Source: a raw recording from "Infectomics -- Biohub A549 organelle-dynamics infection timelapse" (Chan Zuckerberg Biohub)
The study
Live A549 human lung adenocarcinoma cells carrying fluorescent reporters are filmed on Mantis, a combined label-free and light-sheet fluorescence microscope, either uninfected or infected with dengue or Zika virus (MOI 5). There are 81 fields per condition, one well each.

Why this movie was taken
It is one field of the uninfected control well, B2 (no virus or vehicle added), for comparison with the infected wells. It was not chosen for any event and may be uneventful. Left panel: fluorescence, green = CAAX-mScarlet (plasma membrane), magenta = H2B-IFP (nucleus). Right panel: label-free phase of the same field, one plane. No channel reports infection. There are 11 frames, 120 min apart, from 5 h to 25 h after the other wells were infected (taking the archive's 'hours post perturbation' as the first frame); 0.260 µm per pixel. Fluorescence is a projection that may not span the cells' whole depth, shown with gamma 0.7 and fixed contrast; the brightest parts can saturate. Bleaching, drift and focus are uncorrected. Fields of one well can overlap, so they are not independent replicates.

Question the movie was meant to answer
How do the shape, membrane, nuclei and number of uninfected cells in the field behave over these 20 h, as a baseline for the infected wells?

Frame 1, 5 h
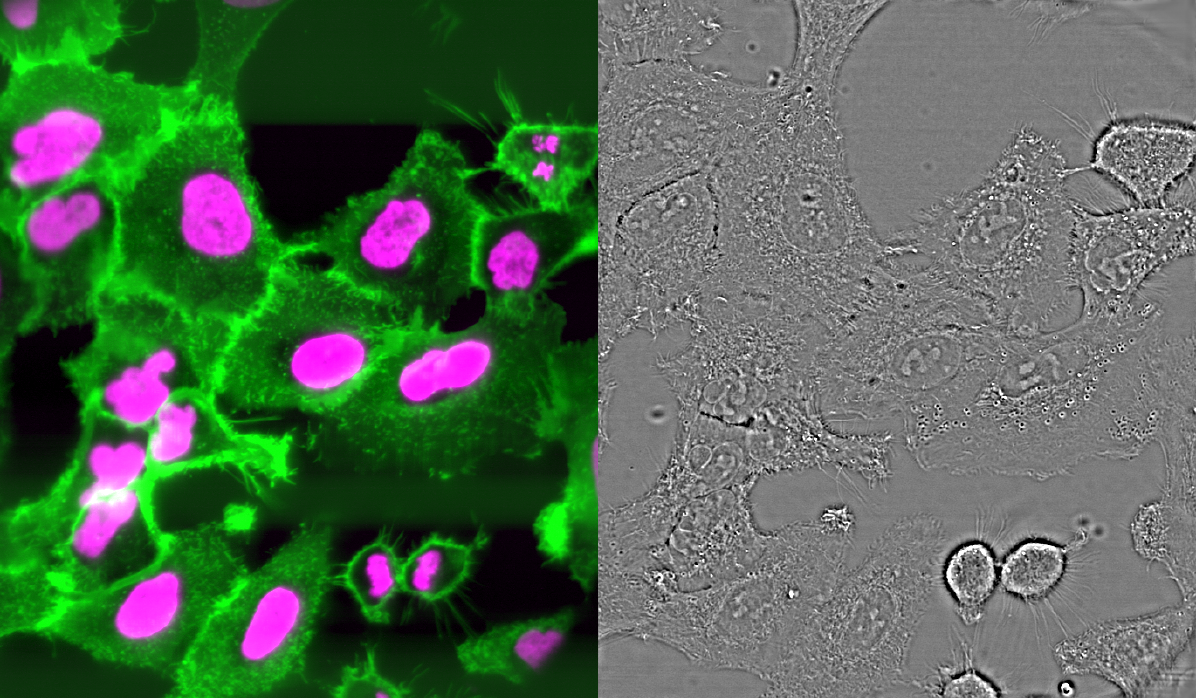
These A549 cells are a lung adenocarcinoma line that grows as a flat, motile epithelial sheet and divides roughly once a day in typical culture. CAAX-mScarlet carries a lipid anchor that holds it on the inner face of the plasma membrane, so it reports cell borders and protrusions; H2B-IFP sits in chromatin and reports nuclear shape and mitosis. Dengue and Zika replicate on ER membranes and can kill or round up host cells, so this well shows how much rounding, death and division occur without virus.

At this point the population is subconfluent and proliferating. Most cells are thinly spread, with smooth oval nuclei, visible nucleoli in phase and short membrane projections over their surfaces, while cell-free gaps, roughly a fifth to a quarter of the field, leave room to spread. A rounded pair is finishing division: each daughter holds a compact, bar-like chromatin mass, and fine retraction fibres still tether both to the substrate. Another rounded cell contains several separate, bright H2B clumps. Its retraction fibres are orderly, so an abnormal mitosis is likelier than early apoptotic fragmentation, but one frame cannot decide. A third rounded cell, also on retraction fibres, is cut off by the lower edge of the field. A crowded cluster has lobed, indented nuclei, probably from compression or the aneuploidy common in this line. One spread cell carries many ring-like droplets, possibly lipid. Irregular nuclei and rounded cells are therefore already part of the uninfected baseline.

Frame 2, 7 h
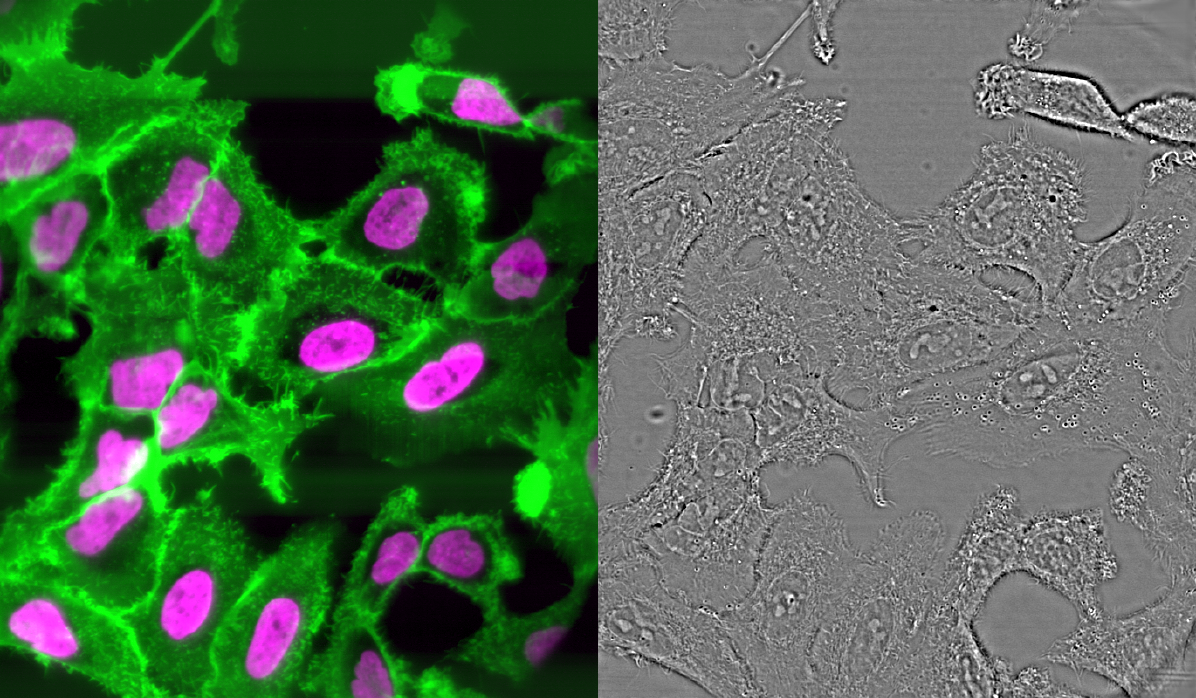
The population is turning over through mitosis and rapid respreading. The rounded pair has become two flat daughters with oval, decondensed nuclei and a shared border, so these cells re-formed interphase nuclei and rebuilt adhesion within 2 h. Farther up the sheet, two smaller nuclei separated by a sharp CAAX border now lie where one large nucleus was. That cell probably divided and respread between frames, although a neighbour moving in cannot be fully excluded.

The cell with clumped H2B has given way to two cells with decondensed nuclei, joined by a narrow neck, so its clumps were probably mitotic chromosomes rather than apoptotic fragments. Both nuclei taper to a point at the neck, and H2B signal runs through it without a break. This is probably a chromatin bridge, a sign that some chromosomes did not separate, although two nuclei drawn tightly to either side of the constriction could blur together. In other cells, chromatin trapped in the bridge delays abscission, and if it is not resolved the bridge can break or the furrow can regress (PMC8699595).

In the crowded cluster, most nuclei are broader and less lobed, so some lobing may have been transient, perhaps from post-mitotic nuclear reassembly. Elsewhere, neighbours partly separate while thin membrane strands span the gap. No cell clearly dies.

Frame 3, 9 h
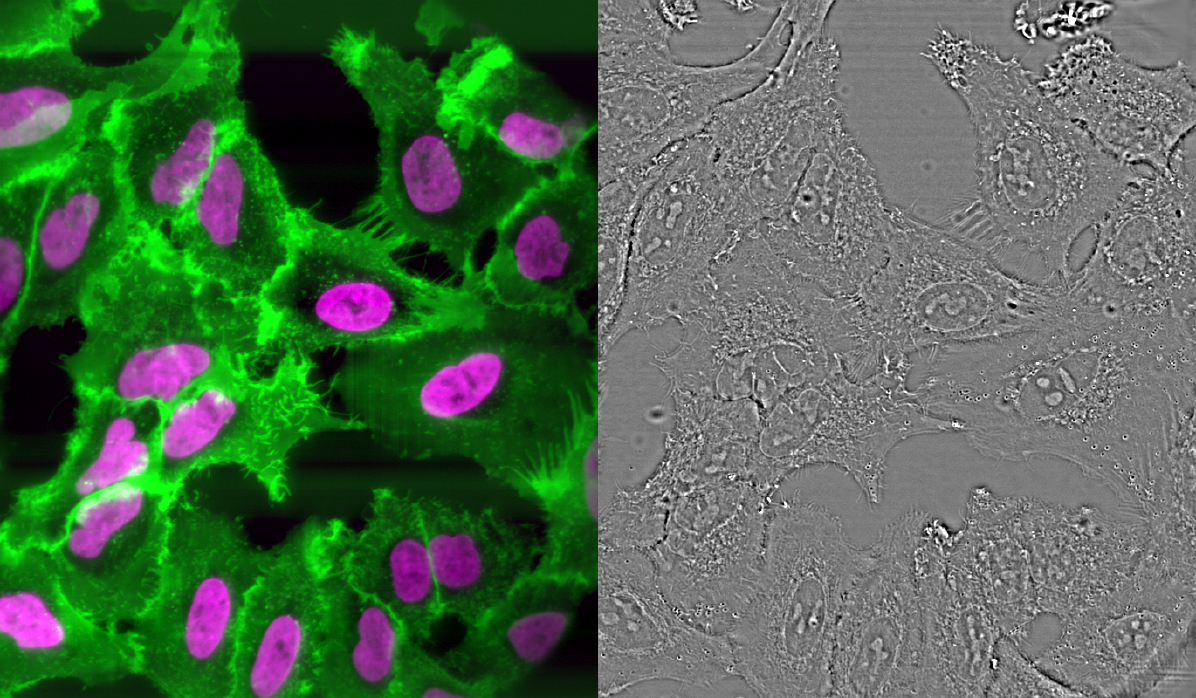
The sheet is mainly rearranging by migration this interval: no mitotic figure is visible. Above the central gap, one cell has polarised into open space, its nucleus moving with it as a ruffled, CAAX-rich protrusion extends ahead. Its contact with the central cell has pulled apart, leaving parallel membrane strands, probably retraction fibres or contacts under tension. The central cell now tapers to one side, consistent with Rac-driven protrusion coupled to actomyosin retraction. Near the bottom, the daughters of the 5 h division have nearly closed the gap beside them, and their nuclei now sit about 12 µm apart, against 16 µm at 7 h, across a straight CAAX border.

Of the two bridged cells, one has flattened around an oval nucleus. A smaller, much dimmer H2B body now abuts that nucleus where the narrow neck was. It may be the partner's nucleus, dimmed where the projection fades toward the field edge, or a detached chromatin lobe, so neither abscission nor furrow regression is shown.

A large, refractile, coarsely granular body with only smeared, faint H2B lies above them at the upper edge, probably a dead-cell remnant; no cell is seen dying there. Cluster nuclei remain notched, weakening the idea that their lobing was mainly transient. The droplet-rich cell shows fewer droplets, through turnover, redistribution or a focal shift in this single phase plane.

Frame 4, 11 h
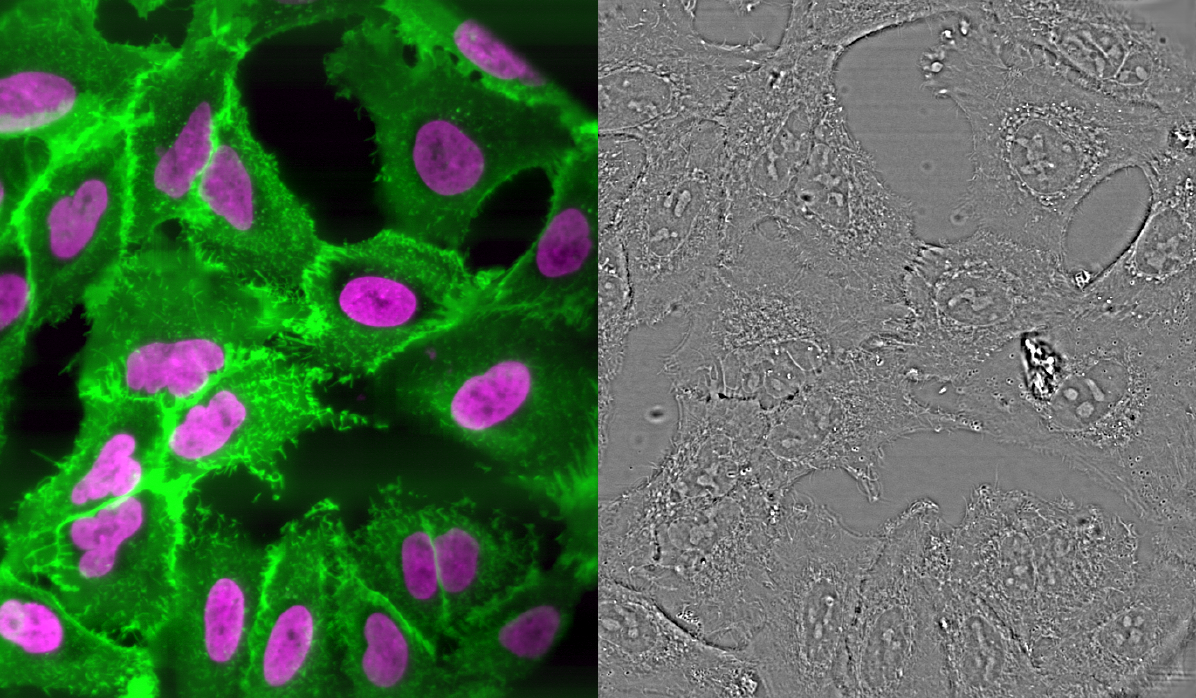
The sheet is still remodelling by migration, with no mitosis or clear death in view. The cell above the central gap has lost its narrow, ruffled front; it is now broad and flat with a rounder nucleus, consistent with actin-driven protrusion collapsing and polarity resetting. A thin lamella from it now reaches the central cell, so the contact that pulled apart by 9 h has at least partly re-formed. On its other flank, a wider gap has opened with smooth, concave edges, suggesting contractile tension along them. The central cell has lost its taper and carries dense short projections around its rim.

A strongly refractile body now lies beside the droplet-rich cell's nucleus, with faint H2B-positive specks beside or within it. It is probably a dead-cell remnant, possibly the one seen at the upper edge at 9 h, which is no longer there; the nucleus beside it looks intact. Whether it is bound, engulfed or just resting is unclear.

At upper right, a large nucleus and a smaller one lie pressed together, both with nucleoli in phase. They are probably the bridged pair of 7 h, but CAAX is too weak at the field edge to show whether a membrane separates them.

One lower cluster nucleus has grown a distinct side lobe while the other three keep theirs, favouring a persistent trait over a post-mitotic phase.

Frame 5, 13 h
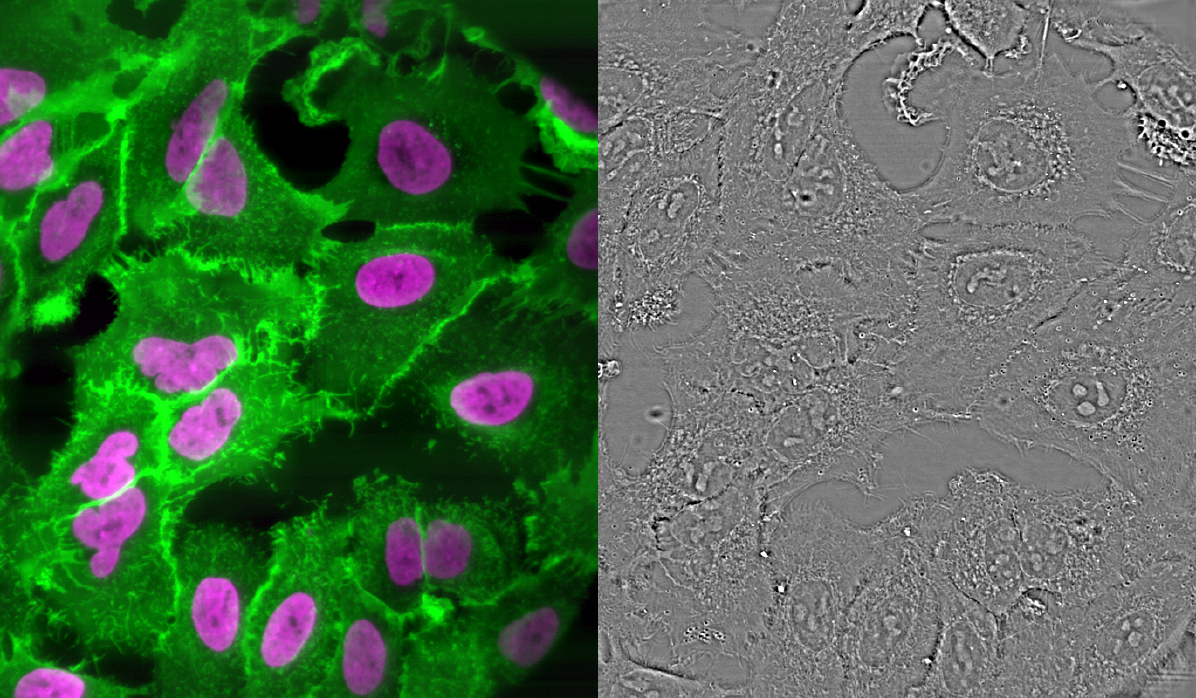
The cells are spreading to close gaps and rebuild contacts; again, no mitosis or clear death is visible. The central cell has flattened, its dense rim of projections giving way to a broad lamella and a long, nearly straight CAAX-rich border with the droplet-rich cell. The straightness suggests a contact under tension, although CAAX reports apposed or overlapping membranes, not junction proteins. Its contact with the cell above has extended, leaving a small slit.

That upper cell has resumed protruding: a curled, ruffled margin now pushes into the open space, probably driven by Rac and Arp2/3-dependent actin assembly. On its other side, parallel spikes cross the narrowed gap, either retraction fibres or new filopodial contacts.

The refractile body has vanished while the droplet-rich cell's nucleus remains intact, favouring detachment of loosely held debris, though uptake cannot be excluded. Beside the left-hand gap, a CAAX-rich tuft without H2B has appeared, granular in phase, probably a local ruffle or blebbing edge. Cluster nuclei stay lobed.

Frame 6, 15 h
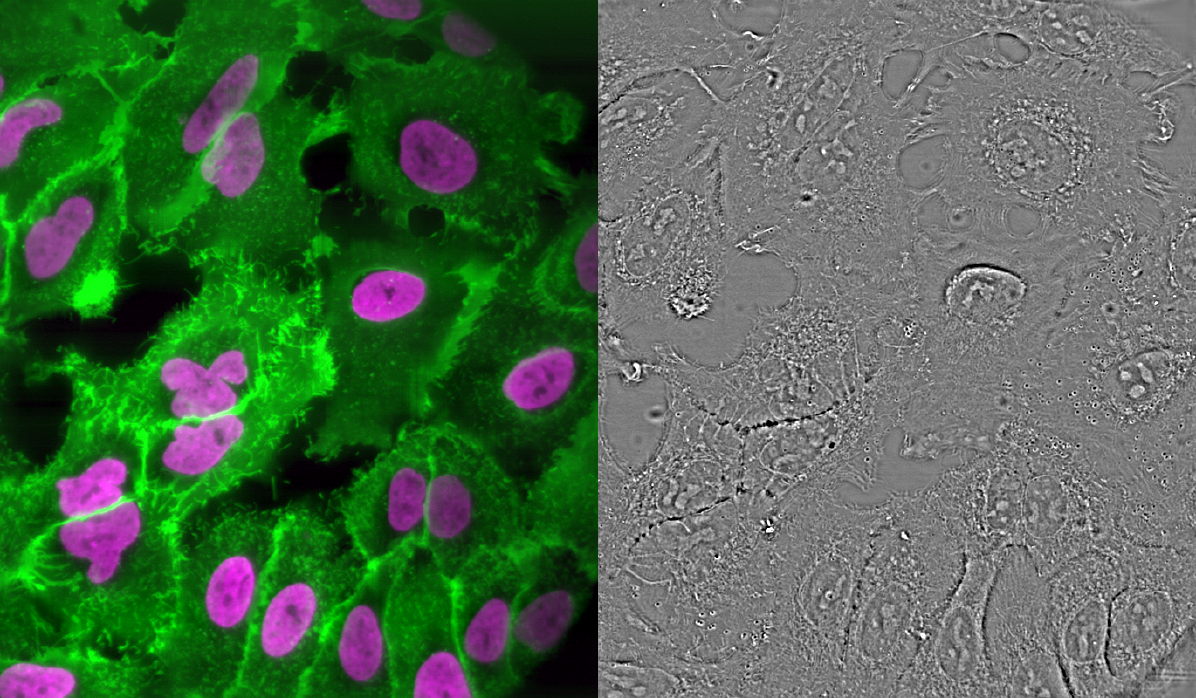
The cells keep closing gaps by spreading, and cell-free space is down to a few per cent of the field. The central cell has sent a broad lamella into the space below it, ending in a ruffled edge that almost reaches the lower cells. Its straight border with the droplet-rich cell has become a broad, fuzzy CAAX band, so these neighbours remodelled that contact within 2 h, probably by overlapping. A strong phase crescent now caps its nucleus, perhaps from a thicker cell body or a fluid-filled space; its chromatin is not condensed into mitotic chromosomes.

The upper cell's protrusion has met its left-hand neighbours, reducing the open space to a small hole. The left-hand gap has widened as the cluster's edge withdraws, while the CAAX-rich tuft persists, so it is not a brief ruffle. One cluster nucleus now has a bulbous side lobe.

At lower right, two nuclei lie across a border where one was visible. The original nucleus has kept its size and H2B content, and the newcomer carries about twice as much, so a cell migrating in fits better than a division. Another nucleus has appeared at the lower edge, again consistent with cells moving into view. No mitotic figure or clear death is visible.

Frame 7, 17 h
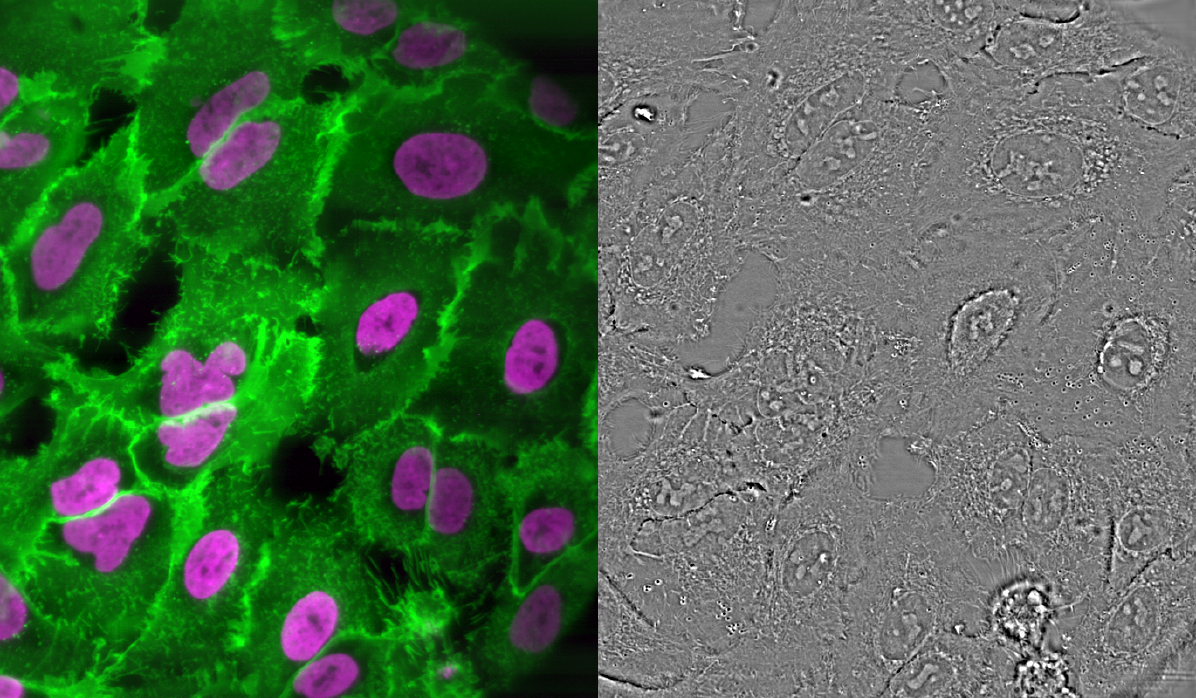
The sheet is closing most of its gaps, but a cell at lower right has pulled off its neighbours and rounded up, either to divide or to die. Two rounded, coarsely granular bodies of similar size now lie there, and one interphase nucleus visible in that area at 15 h is missing. Each body contains only a small, faint H2B patch, and parallel membrane strands fringe a new opening beside them, as if a cell shrank and left retraction fibres. Two matched bodies suit daughters late in cytokinesis, while so little H2B suits a dying cell unless most chromatin lies above the projection. Blebbing does not decide it, because cells bleb during spreading and cytokinesis as well as apoptosis (PMC6391022).

Elsewhere, spreading has reduced the space below the central cell to a small, rounded hole, and the slit beneath the upper cell has closed into a continuous CAAX border. The cell carrying the CAAX-rich tuft has spread into the left-hand gap and the tuft is gone, so it was probably reabsorbed. The central cell's nuclear crescent has faded, while a similar bright rim now edges the droplet-rich cell's nucleus, so this is a passing feature of healthy-looking cells. Cluster nuclei remain lobed, though one projection has become shorter and broader, showing that their outlines can deform.

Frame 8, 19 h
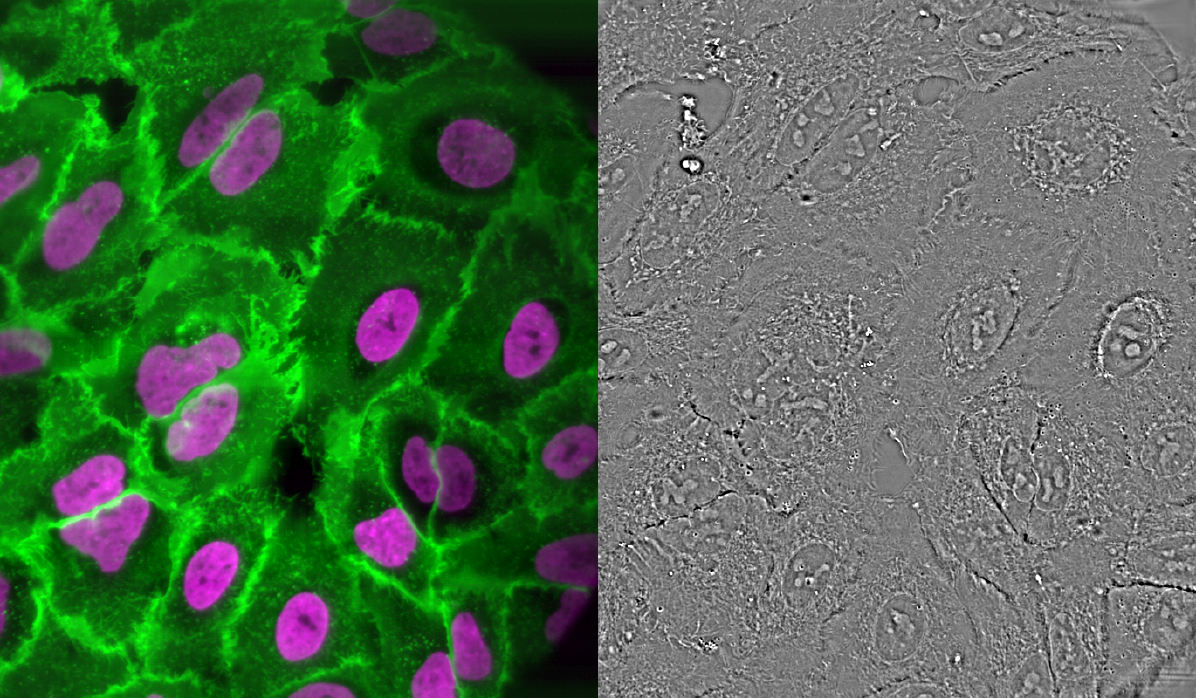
The sheet is becoming more continuous, and the rounding at lower right now looks more like division than death. The two rounded bodies are gone, and flat cells with intact, bright H2B nuclei and sharp CAAX borders occupy that area. Two of these nuclei lie side by side across a straight border, about 12 µm from where the bodies were, and carry nearly equal H2B, as sisters would. A cell whose rounded daughters blebbed, left retraction fibres and then respread fits well; most of their chromatin could have lain outside the projection at 17 h. Detachment of a dead cell followed by neighbours moving in remains possible, because no nucleus can be traced across the interval, and a third, brighter and more angular nucleus nearby has no clear origin.

The left-hand gap has closed, and the hole below the central cell has narrowed as its neighbours spread. The upper cluster nucleus has changed from two bulges to one broad side lobe, and its lower neighbour now has a cleft, so these nuclei keep remodelling, probably under cytoskeletal forces. A string of refractile bodies without clear H2B now lies beside an upper-left hole, probably debris; no cell is seen dying there.

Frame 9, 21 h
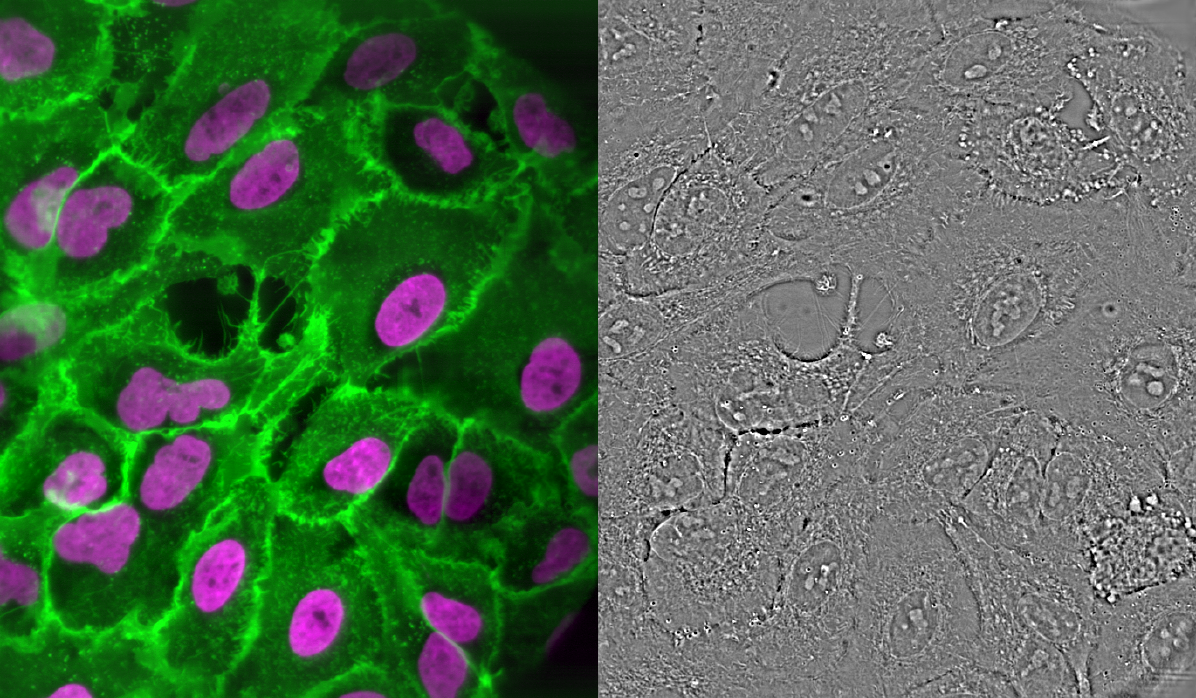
The large, flat cell at upper right has probably divided. Its single big nucleus, ringed by droplets at 19 h, is replaced by two smaller, intact nuclei in separate cells. Both cells carry droplet-like granules, as expected if organelles were shared at cytokinesis. A gap crossed by strands lies between them. Mitosis itself fell between frames, so a neighbour moving in remains possible.

The sheet has also torn open above the cluster. Its upper cell has pulled back from the serrated contact it held at 19 h, leaving a concave edge, thin retraction fibres and two small, granular, CAAX-positive bodies without H2B, probably shed membrane or debris. Its nucleus is now more elongated and lobed while its lower neighbour has lost its cleft, consistent with changing cytoskeletal load. Spreading cells have reduced the hole below the central cell to a slit.

At lower right, one cell has become coarsely granular, perhaps rounding or blebbing; its nucleus shows no fragmentation, so death is not established.

